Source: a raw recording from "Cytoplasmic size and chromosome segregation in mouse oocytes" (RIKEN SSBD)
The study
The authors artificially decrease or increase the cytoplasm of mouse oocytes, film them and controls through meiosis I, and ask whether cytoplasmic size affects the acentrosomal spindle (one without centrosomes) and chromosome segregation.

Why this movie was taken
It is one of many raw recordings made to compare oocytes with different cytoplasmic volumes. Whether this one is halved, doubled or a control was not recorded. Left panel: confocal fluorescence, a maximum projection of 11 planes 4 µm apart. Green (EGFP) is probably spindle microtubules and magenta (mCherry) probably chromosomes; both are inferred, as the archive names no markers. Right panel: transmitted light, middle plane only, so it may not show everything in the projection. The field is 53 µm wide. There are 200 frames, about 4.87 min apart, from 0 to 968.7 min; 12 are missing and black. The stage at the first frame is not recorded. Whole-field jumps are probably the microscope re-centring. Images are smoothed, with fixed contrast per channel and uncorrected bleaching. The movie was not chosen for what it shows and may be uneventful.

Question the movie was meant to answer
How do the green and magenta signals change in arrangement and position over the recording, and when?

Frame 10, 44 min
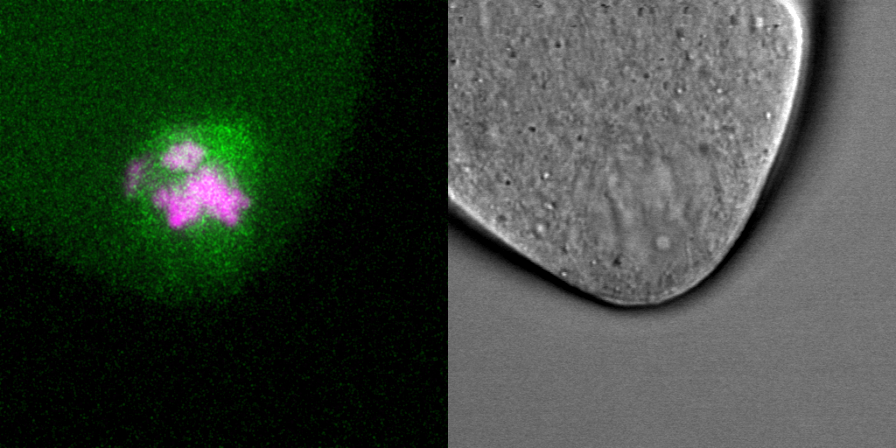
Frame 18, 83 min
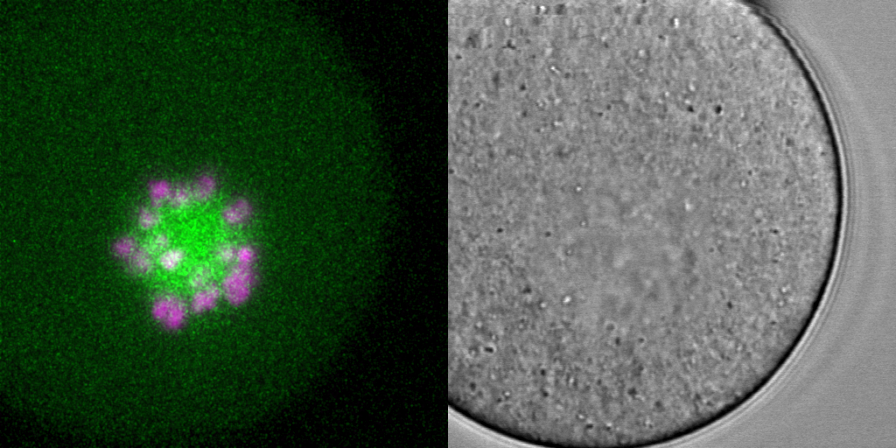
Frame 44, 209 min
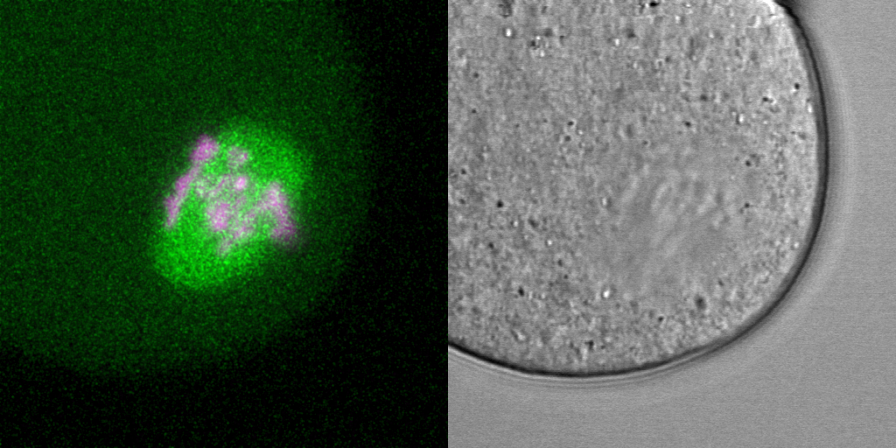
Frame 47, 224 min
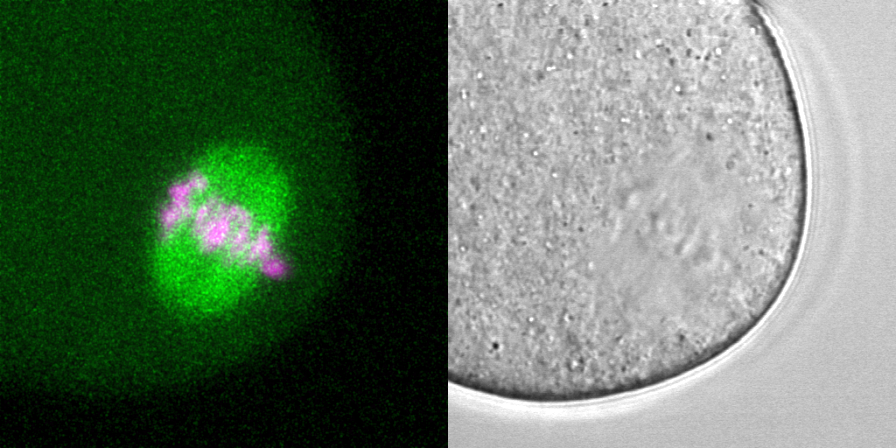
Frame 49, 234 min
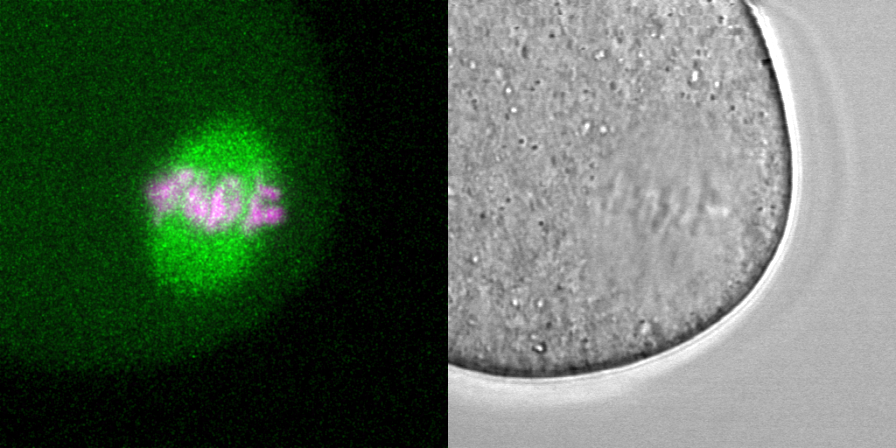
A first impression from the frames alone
The spindle seems to return to the side of the cell it came from, starting when it becomes bipolar. Seen: the nucleus starts beside one stretch of cortex. The assembly moves inward by about 83 min and dwells at 20-23 µm depth until about 166 min. It then approaches cortex on the same side, with outward movement beginning as the ball elongates. During the dwell the ball appears to remain several micrometres off-centre toward that side. Known: in other mouse oocytes the first meiotic spindle tends to move toward the nearer cortex through an actin-dependent route. Inference: incomplete centring may preserve the original asymmetry, and bipolarization, or a cell-cycle change at the same time, may start the outward movement. The earlier notes describe both trips but not the shared side or the coincidence with elongation. Rolling before 83 min and movement in depth cannot be excluded.

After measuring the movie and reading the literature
Off-centre mouse egg spindle returns to nearer edge
In this mouse egg cell, seen in flattened images, the chromosomes start near one edge, move inward without reaching the middle, and drift back toward the same side, starting at about the time the spindle becomes two-ended or slightly before; this is what known rules of spindle movement predict.

What could not be tested comes first. The archive gives only a flattened projection, so movement in depth is unknown; granules could not be registered between frames; and no movie perturbs actin or spindle assembly. Cause and mechanism are therefore inference.

A mouse oocyte places its first meiotic spindle near its surface to make a small polar body. In this cell the chromosomes begin close to one stretch of surface. Their distance from the cell centre falls from 19-20 µm to 8.8 µm by 83 min, averages 6.8 µm between 100 and 150 min, and rises to 13-14 µm as they return to the original side. Transmitted-light rims agree during the dwell. Part of the inward trip is shape: the cell bulged into a cone and then rounded up, which supplies about half of the depth gained between frames 10 and 18.

The same-side claim rests on few cells. It is direct in 1 of 2 peripheral-nucleus cells. In the second, L27, the uncorrected direction ends 70-80 degrees away, and agrees only after a noisy rotation correction. Rolling is real: in L34 pattern and offset direction turn together by 75-80 degrees at frames 58-70. Overall they correlate at r=0.58, but with a slope of 0.39 and no significant correlation at frames 35-58, so the correction is imperfect. A tilt into depth could mimic part of the trip.

The proposed trigger is not supported. Outward drift breaks before in-plane elongation in 2 of 2 peripheral cells, by 11-14 min in L34 and about 22 min in L27. Shorter fits in L34 keep the order with slightly overlapping intervals. Against my reading, most travel follows elongation in L34, L5's main approach follows it, and elongation hidden in depth could produce the apparent order. A shared cell-cycle cue fits equally well.

The simplest account is incomplete centring followed by movement to the nearer cortex. PMC8077531, the nearest paper opened, already says that the imbalance begins with slightly off-centre assembly and that spindles go to the closest cortex. PMC7054987 shows centring activity persisting in meiosis I. The finding is an ordinary example of a known kind. The source abstract does not mention it; the full paper was unavailable.

One unplanned detail remains: in 2 of 2 peripheral cells the spindle moves broadside, its axis a median 84-85 degrees from the outward direction, where PMC8077531 describes long-axis movement. Without depth information this is only a lead.

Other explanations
1. Whole-cell rolling or tilt in z as the main cause of the trip, about 15%. For: a turn of about 75-80 degrees at frames 58-70; rolling would turn an in-plane offset into an unseen z offset. Against: corrected direction stays within about 35-40 degrees of its start, and the rim stays sharp with constant radius at frames 13-36. Not excluded.
2. Shape change alone: rejected as the only cause, since the centre offset itself falls 10.7 µm over frames 3-18; it accounts for about half of the depth gain at frames 10-18.
3. Bipolarization starts the outward motion, about 15%. Against: order of breaks in 2 of 2 peripheral cells; PMC8077531 cites chromosome off-centring without microtubules. For: the events are close in time, most travel follows elongation, and hidden elongation in z is possible.
4. One cell-cycle cue for both: compatible with the best explanation and not separable here.
5. Chance direction: about 25% per cell for agreement within 45 degrees in the plane. With one uncorrected match in two cells, chance is not excluded statistically.

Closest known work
Nearest: PMC8077531 (opened). Same: imbalance starts from slightly off-centre assembly; spindle goes to the closest cortex. Differs: says movement is along the long axis; does not follow a peripheral nucleus through inward movement and return in the passages read. What is left as new is only that paired history in one clear cell and one weaker cell, plus an unplanned broadside orientation.
PMC7054987 (opened): a nonspecific centring mechanism persists in meiosis I beside spindle off-centring. Differs: shown with oil droplets; it cites Brunet and Maro 2007 on germinal vesicle position, which was not read and may already describe this.
PMC6168559 (opened): germinal vesicle, and hence spindle, often off-centre in follicle-enclosed oocytes; bipolar spindle by 3-4 h, migration at 4-7 h.
PMC6959240 (opened): FMN2-driven start of migration from a central position.
PMC7253481 (opened): bipolarization; no hits for cortex or migration.
PMC7341875 (abstract only): pre- and post-anaphase spindle migration.

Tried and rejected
Granule registration: a check printed nothing; a check gave peaks of 0.15-0.20 against a median of about 0.14 across trial rotations, with shifts that did not match the circle fit. A plain translation test on one frame with added noise recovered the shift at 0.69-0.91; this used a simpler correlation than a check, so it is not a full positive control. Granules probably lose identity in 4.9 min (inference).
L10 circle fits after frame 112 discarded (spindle brightness corrupted the outline). L27 radius unreliable, worst at frame 44; depth used for its timing. Aspect ratio before about frame 10 in L34 ignored (little green).
Cell-size class is inferred only: R about 28-30 µm in L34 and mostly 24-30 in L27, against about 34-38 in L5 and L10. Treatment is not recorded, and no claim about halved oocytes is made.

